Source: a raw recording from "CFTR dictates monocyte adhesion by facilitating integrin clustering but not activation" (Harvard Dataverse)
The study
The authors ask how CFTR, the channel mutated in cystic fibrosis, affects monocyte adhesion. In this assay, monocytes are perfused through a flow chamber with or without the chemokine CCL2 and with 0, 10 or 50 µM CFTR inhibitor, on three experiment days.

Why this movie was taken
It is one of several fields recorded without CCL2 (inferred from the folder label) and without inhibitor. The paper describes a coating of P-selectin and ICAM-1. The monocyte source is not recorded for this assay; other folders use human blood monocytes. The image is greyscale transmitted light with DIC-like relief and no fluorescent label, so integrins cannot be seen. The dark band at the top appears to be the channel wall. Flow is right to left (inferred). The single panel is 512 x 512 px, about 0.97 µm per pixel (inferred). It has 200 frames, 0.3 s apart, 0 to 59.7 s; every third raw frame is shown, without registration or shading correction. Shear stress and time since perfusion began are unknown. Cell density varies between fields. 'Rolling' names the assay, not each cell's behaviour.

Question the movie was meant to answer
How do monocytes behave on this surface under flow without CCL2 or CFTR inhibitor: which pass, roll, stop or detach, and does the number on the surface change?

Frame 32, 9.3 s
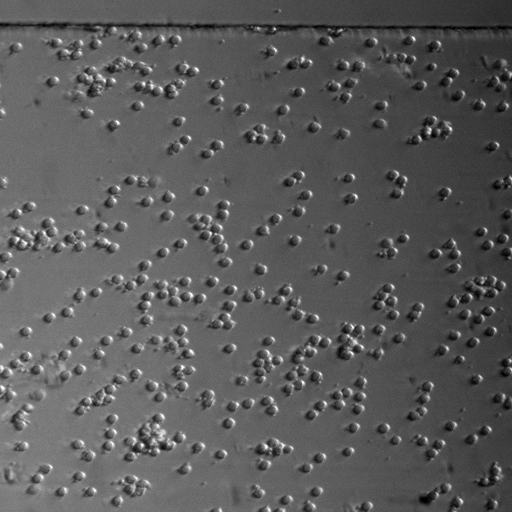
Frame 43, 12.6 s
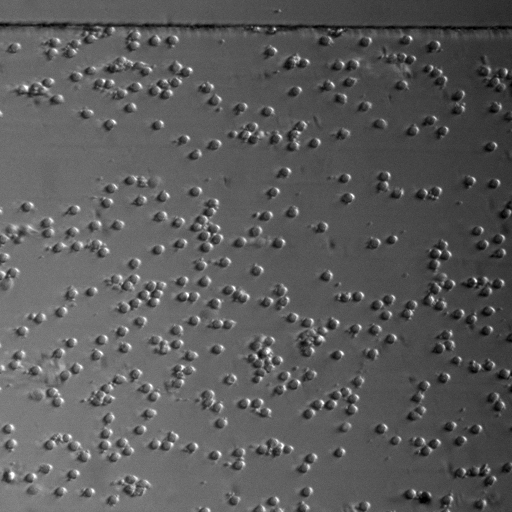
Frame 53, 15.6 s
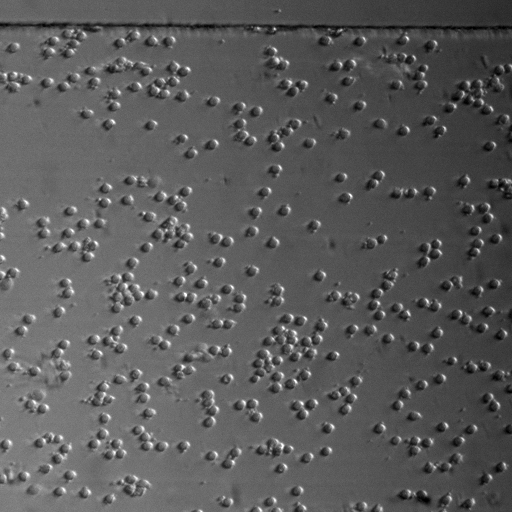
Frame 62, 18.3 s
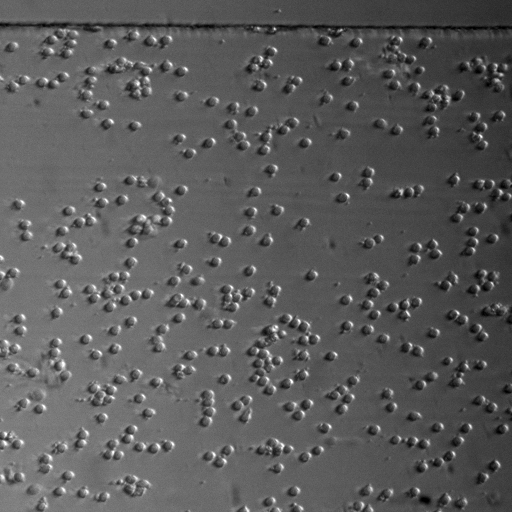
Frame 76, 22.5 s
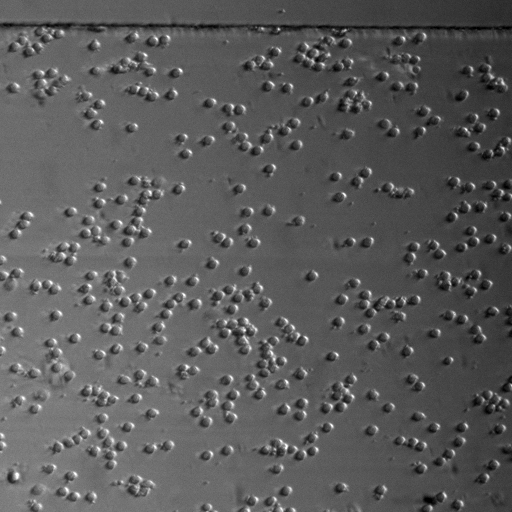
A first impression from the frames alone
The arrested minority seems to be set before recording, with almost no rolling cells joining it. The notes count about 50 monocytes in place from 7 to 15.6 s, about 40 still in place at 59.7 s, and about 12% of cells in place from 30 to 60 s. The 30-60 s cohort is therefore nearly the same size as the survivors from 7 s. This suggests few later arrivals became long-held, although many cells entered and rolled or paused on the same coating. A memoryless pause would decay faster and be refilled. Two populations fit better: a fixed subset (pre-activated, damaged or platelet-bearing cells, or sticky sites) and a rolling majority that does not convert within about 50 s. This weakens the notes' suggestion of integrin activation by PSGL-1 during rolling, which in neutrophils would be fast enough to add new arrests throughout. The counts are approximate and the stillness criteria may differ between windows.

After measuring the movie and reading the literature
Stuck monocytes barely change, but not everywhere
In this one-minute recording nearly all of about 51 stuck white blood cells stayed stuck and only about three rolling cells joined them, but in two of three other recordings labelled with the same condition 7 and about 26 rolling cells stopped and held, so the stuck group is not a closed set in general.

The first reader proposed that the stationary monocytes were fixed before filming and that rolling cells almost never join them. What cannot be tested here comes first: perfusion time, shear and coating of each field, cell identity and integrin state are unknown, so no cause is shown.

In this field the stability is real. After correcting the stage jolts, the held number stays at 50-60 by one strict rule. Of 51 cells held at the start, the tracker lost 19, but kymographs show most still there; about two to four really left. Three rollers decelerated and stayed, near 10, 20 and 34 s, and one aggregate of about four or five cells landed from flow at 33 s and stuck. My early automated counts suggested more turnover, but mostly counted fragments and slow rollers.

Are there two kinds of stop? Pauses of rolling cells in main release at 0.45 per second at age 5-10 s and 0.08 afterwards, whereas about 47-49 of 51 old cells outlast the movie. This favours the reader. But with a tighter position rule and ages above 8 s the release rate is flat (0.146 versus 0.132, p=0.88), so part of the early fall is slow rolling, and cells already held at frame 1 are selected for long holds.

The closed set does not hold across fields with the same label. Checked on kymographs, rolled-in arrests held at least 15 s number 3 of 4 candidates here, 7 of 11 in NA6, about 26 of 30 in NA5 and 0 in NA3. NA5's held count grows from 147 to 210. Per mover-second, main and NA5 differ about 47-fold, which a fixed cell fraction would not readily give. NA5 could however be a different channel or mislabelled, and NA3 supports the reader. Two CCL2 fields gave 0 and 1 candidates but contain few rollers.

Could processing create this? Averaging seven rows for a kymograph can blend neighbours, and template tracking swaps touching cells; that produced 1 of 4, 4 of 11 and about 4 of 30 false or unclear cases, which I removed by eye, unblinded. It does not produce cells seen moving in and stopping. Showing every third raw frame hides only sub-0.3 s motion; the one-minute excerpt censors long holds.

My preferred account, at about even odds, is slow accumulation at a field-dependent rate; a special cell subset remains possible. The argument against PSGL-1 signalling is not supported: in neutrophils on P-selectin, whole-cell integrin extension takes at least 30 s to minutes (PMC9692129). What is left as new is only these counts. The source article could not be opened; its record has no turnover analysis.

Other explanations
(1) Fixed subset of cells (pre-activated, damaged or platelet-bearing). For: about 47-49 of 51 stay; in main old holds outlast new pauses; an aggregate with small particles (identity not shown) stuck at once. Against: curated rolled-in arrests per mover-second are 3/10,215 (2.9e-4) in main, 7/12,375 (5.7e-4) in NA6, about 26/1,890 (1.4e-2) in NA5 and 0 in NA3 (counts; movers), about 47-fold between main and NA5. A fixed fraction of one suspension should not vary so much, unless suspension or label differs. Likelihood about 0.25.
(2) Coating, shear or time differences between fields. For: the same spread; NA3 rolls fastest (about 2.5 px/s) and gains none, NA5 slowest (about 1.5) and gains most, but this is four fields. Against or neutral: new arrests are not significantly nearer held cells than other mobile cells (NA5 18.3 vs 19.8 px, p=0.058; NA6 43.0 vs 42.9 px, p=0.91; uncurated lists), which does not test patches fully. About 0.5 for the field differences, overlapping the main explanation.
(3) One memoryless pause. Unlikely from age 5 s in main, NA5 and NA6 (all three radii p<0.03), not rejected at 1.5 or 2 px from age 8 s in any field (p 0.09-0.88), nor in NA3 from 5 s at 1.5 or 2 px (p 0.33, 0.66). About 0.1.
(4) Tracking artefact. Explains most apparent turnover in checks and 1 of 4, 4 of 11 and about 4 of 30 false or unclear arrests; not the clear kymographs.
(5) NA5 mislabelled or recorded differently: not excluded; mostly static like the CCL2 fields. Without NA5 the contrast is only 3 versus 7 versus 0.

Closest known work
Nearest opened: PMC9692129 (passages): human neutrophils on P-selectin with or without ICAM-1, no chemokine; whole-cell integrin extension needs >=30 s to minutes under force, local activation sub-second. Same: chemokine-free P-selectin/ICAM-1 adhesion. Differs: neutrophils already firmly adhered; no turnover between rolling and held cells. It weakens the reader's premise that PSGL-1 activation would add many arrests within a minute.
PMC5291781 (passages): neutrophils adhere firmly on P-selectin alone; calcium burst about 75 s later at 0.2 Pa. Differs: cell type, read-out.
PMC13685610 (passages): follow-up citing the source paper; states that monocytes roll and then adhere after chemokine; no dwell analysis in the passages read.
PMC3656870 (abstract only): two populations of alpha4beta1/VCAM-1 complexes in THP-1 adhesion; different ligand and scale.
Left as new: only the counts of monocytes joining and leaving the held set in these fields.

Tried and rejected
Wall-band correlation for drift, replaced by whole-field correlation (a check failed, 13 worked). Anchored dwell times suggested steady refilling (28 later holds >=20 s); classification and kymographs showed many were fragments of old cells. Adaptive templates counted slow rollers as holds. The strict version timed out and was rewritten. Automated old/new loss rates (main 0.0089 vs 0.0294/s; NA3 0.0089 vs 0.0407; NA5 0.0027 vs 0.0164; NA6 0.0103 vs 0.0487) all point to old cells lasting longer but are inflated by fragmentation, so are not primary evidence. A claim that pauses keep hardening beyond 8-10 s was dropped after the tight-radius test. Clustering beside held cells: not significant.

